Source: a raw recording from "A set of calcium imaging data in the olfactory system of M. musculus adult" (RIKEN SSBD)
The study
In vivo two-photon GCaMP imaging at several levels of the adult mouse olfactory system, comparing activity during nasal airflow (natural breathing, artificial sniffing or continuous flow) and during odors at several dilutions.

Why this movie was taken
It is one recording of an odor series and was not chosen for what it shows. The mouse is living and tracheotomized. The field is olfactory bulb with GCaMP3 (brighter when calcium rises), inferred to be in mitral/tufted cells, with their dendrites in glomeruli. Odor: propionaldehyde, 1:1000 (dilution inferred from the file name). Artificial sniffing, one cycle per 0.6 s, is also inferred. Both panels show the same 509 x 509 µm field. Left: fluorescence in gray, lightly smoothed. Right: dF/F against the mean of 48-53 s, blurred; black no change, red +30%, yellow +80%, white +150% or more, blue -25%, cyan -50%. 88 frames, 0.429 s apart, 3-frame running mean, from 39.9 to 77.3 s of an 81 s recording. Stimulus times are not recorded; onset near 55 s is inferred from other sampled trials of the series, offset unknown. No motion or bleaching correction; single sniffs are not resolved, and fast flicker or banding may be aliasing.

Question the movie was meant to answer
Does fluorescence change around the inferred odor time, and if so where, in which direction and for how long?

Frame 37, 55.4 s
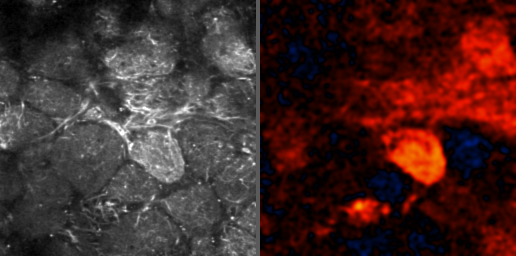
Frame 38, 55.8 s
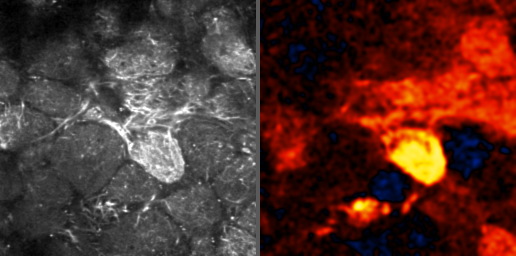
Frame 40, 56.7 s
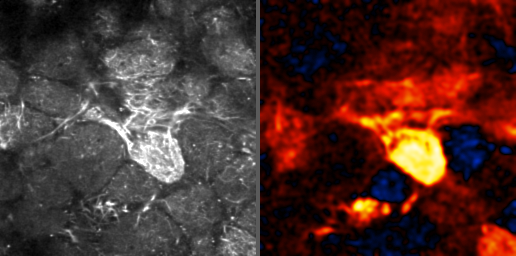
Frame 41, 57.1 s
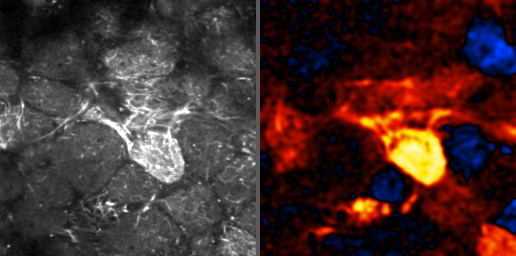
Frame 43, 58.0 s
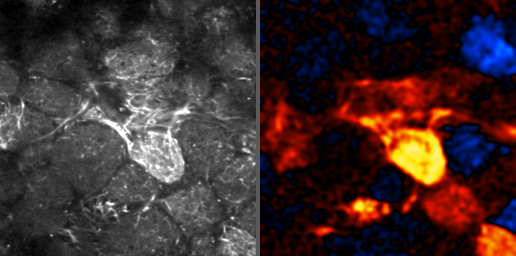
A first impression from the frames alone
Brief excitation turns into suppression that ignores the presumed offset. Seen: the glomerulus is up by about 30% at 55.4 s, at reference at 56.7 s, at -15% by 57.1 s, about -25% later, and still near -15% at 77.3 s. The fall near 67 s in the excited channels, and the simultaneous rise of the glomerulus right of centre, leave no matching step here. The notes say the early burst recurs in two other trials but the suppression varies in size and speed. Established: most suppressed mitral/tufted glomeruli elsewhere also have reduced glutamate input (PMC8059884). Inference: an early volley may be followed by depolarization block or adaptation of tonically active sensory neurons, receptor antagonism, or long-lasting presynaptic or short-axon inhibition. Persistence past the offset argues against inhibition simply tracking the central glomerulus.

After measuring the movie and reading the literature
A suppressed glomerulus does react when odor ends
One smell-processing unit in the mouse olfactory bulb brightens for about a second when an odor arrives and then dims below its starting level; in all three recordings it turns upward when the odor seems to stop, but most of the dimming outlasts that moment.

No stimulus record, blank trial or input measurement exists here, so every statement about cause is inference. What is seen concerns one glomerulus in three movies.

The upper-right glomerulus truly changes from excitation to suppression. In the main movie it rises to +45% at 55.8 s, is back at reference at 56.7 s and is at -29% by 58-60 s. The display's own dF/F gives about +34% and -25%. Displacement is within 0.5 um, sharpness holds, and pixels scale together. A diffuse glow accompanies the onset, but a local burst remains after subtracting it. Starting fluorescence is similar in the three files.

The first reader's claim that the glomerulus ignores the presumed offset is half right. As the excited central glomerulus collapses, the upper-right one dips a little further and then turns upward, with fitted breaks at 67.9, 68.2 and 68.6 s in three of three movies. The later rises, 4.0, 6.4 and 5.8% per second, exceed the baseline maxima of 2.8, 4.1 and 3.3, and nothing comparable occurs from 59.5 to 65.5 s; the break survives different regions and haze subtraction. So there is a matching event. But it is small: measured from the earlier plateau, only 20, 34 and 20% of the suppression is gone by 70-72 s, and 29, 50 and 41% by 74-77 s. Much of the third movie's rise merely reverses the dip. Half or more of the suppression therefore outlasts the presumed odor.

That tail is partly shared: glomeruli that had been excited also end 9 to 13% below reference, and only one of three movies shows a clearly deeper residue here. Lingering odor may add to it, since the lower-right glomerulus stays active until about 74 s. 

The best account is an ordinary biphasic response with a small offset-linked part and a larger slow part. A process that wholly ignores offset is disfavoured; a slow process as the main part is not. Strict tracking of the central glomerulus is disfavoured, because that signal falls by two thirds while suppression hardly changes. Interglomerular inhibition and loss of sensory input cannot be separated. Literature points both ways: matched glutamate suppression is usual in PMC8059884, while suppression survives GABA-B block in PMC8578712.

A shift of suppression towards a left glomerulus over the three movies is the only unusual feature, on inferred order and n = 3. Biphasic and suppressed glomeruli are known; PMC8059884 is the nearest paper opened. The probable source, Iwata et al. 2017, was not readable, so whether Figure S4 shows this is unknown.

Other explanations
1. Process started at onset that runs its own course (depolarization block, desensitization, long presynaptic inhibition). For: 50-80% of suppression remains after the break. Against as sole cause: the break in 3/3. As main component about 30%; as sole cause under 10%.
2. Reduced sensory input to a tonically active glomerulus (receptor inhibition, adaptation). For: PMC8059884 finds suppressive calcium usually matched by glutamate suppression, and biphasic glutamate in 26/748 pairs. Not testable here; fits either maintained or slow suppression.
3. Interglomerular or other postsynaptic inhibition. For: a second suppressed glomerulus reverses at offset. Not testable here. GABA-B presynaptic inhibition is less likely by literature: suppression persisted under CGP35348 in PMC8578712.
4. Inhibition strictly proportional to the central glomerulus: disfavoured in the main movie, where it falls from +139 to about +45% while UR stays near -30%. A saturating or delayed relation, or another source, remains.
5. Motion, focus, bleaching, haze: tested, under 3% as sole cause. Haze contributes to the burst. The dip at offset shrinks with haze subtraction in the main movie (-43.7 to -43.3%) but stays in the other two.
6. Change of nasal flow rather than odor offset at 67-68 s: cannot be excluded.

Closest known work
Nearest opened: PMC8059884 (in part). Same: suppressive and biphasic glomerular signals on M/T cells, biphasic in 26 of 748 glutamate pairs (3.5%). Differs: odors of 2-4 s; in passages read, no test of recovery timing against offset; suppressive calcium with excitatory glutamate in one glomerulus was rare. Left as new: only the time course over a longer presumed stimulus, in one glomerulus.
PMC8578712 (in part): M/T suppression persists under GABA-B block and is lost with APV+NBQX; no pharmacology here.
PMC4219419 (in part): 15-s odors, propanal in the panel; tufted cells phasic-tonic, mitral cells varied; passages read do not describe burst then below-baseline.
PMC11908152 preprint (in part): suppressed M/T glomeruli, suppression correlated with population excitation; no after-odor course in passages read.
PMC3610170 (in part): offset responses through sniff changes in awake mice.
PMC7335155 (in part): OSN antagonism, inhibitory responses in glomeruli.
PMC4585128, PMC8474650, PMC13116878: abstracts only. Economo et al. 2016: not opened, known from citations.

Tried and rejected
Motion, focus, saturation, bleaching and haze as sole causes. Five ROI/subtraction versions all keep the break. Random-disc control is only partly specific. My first statement that the suppression is 'maintained' by odor at 80% was too strong: a check shows 66-80% of it left at 70-72 s, so it was lowered. A fourth trial was unavailable; the last search was refused.

Processing: the 3-frame mean (1.3 s) blurs burst duration and edges by about a frame and cannot set exact onset or break times; it lowers but does not create a sustained step. Sniff aliasing (0.6 s cycle, 0.429 s frames; about 1.5 s period by calculation) could ripple the trace but not hold it 30% down. The left contrast scale may have a removed offset, so percentages differ from the right panel (-30 against about -26%). The clip ends at 77.3 s, so full recovery is unseen. A single optical plane mixes light from depth.

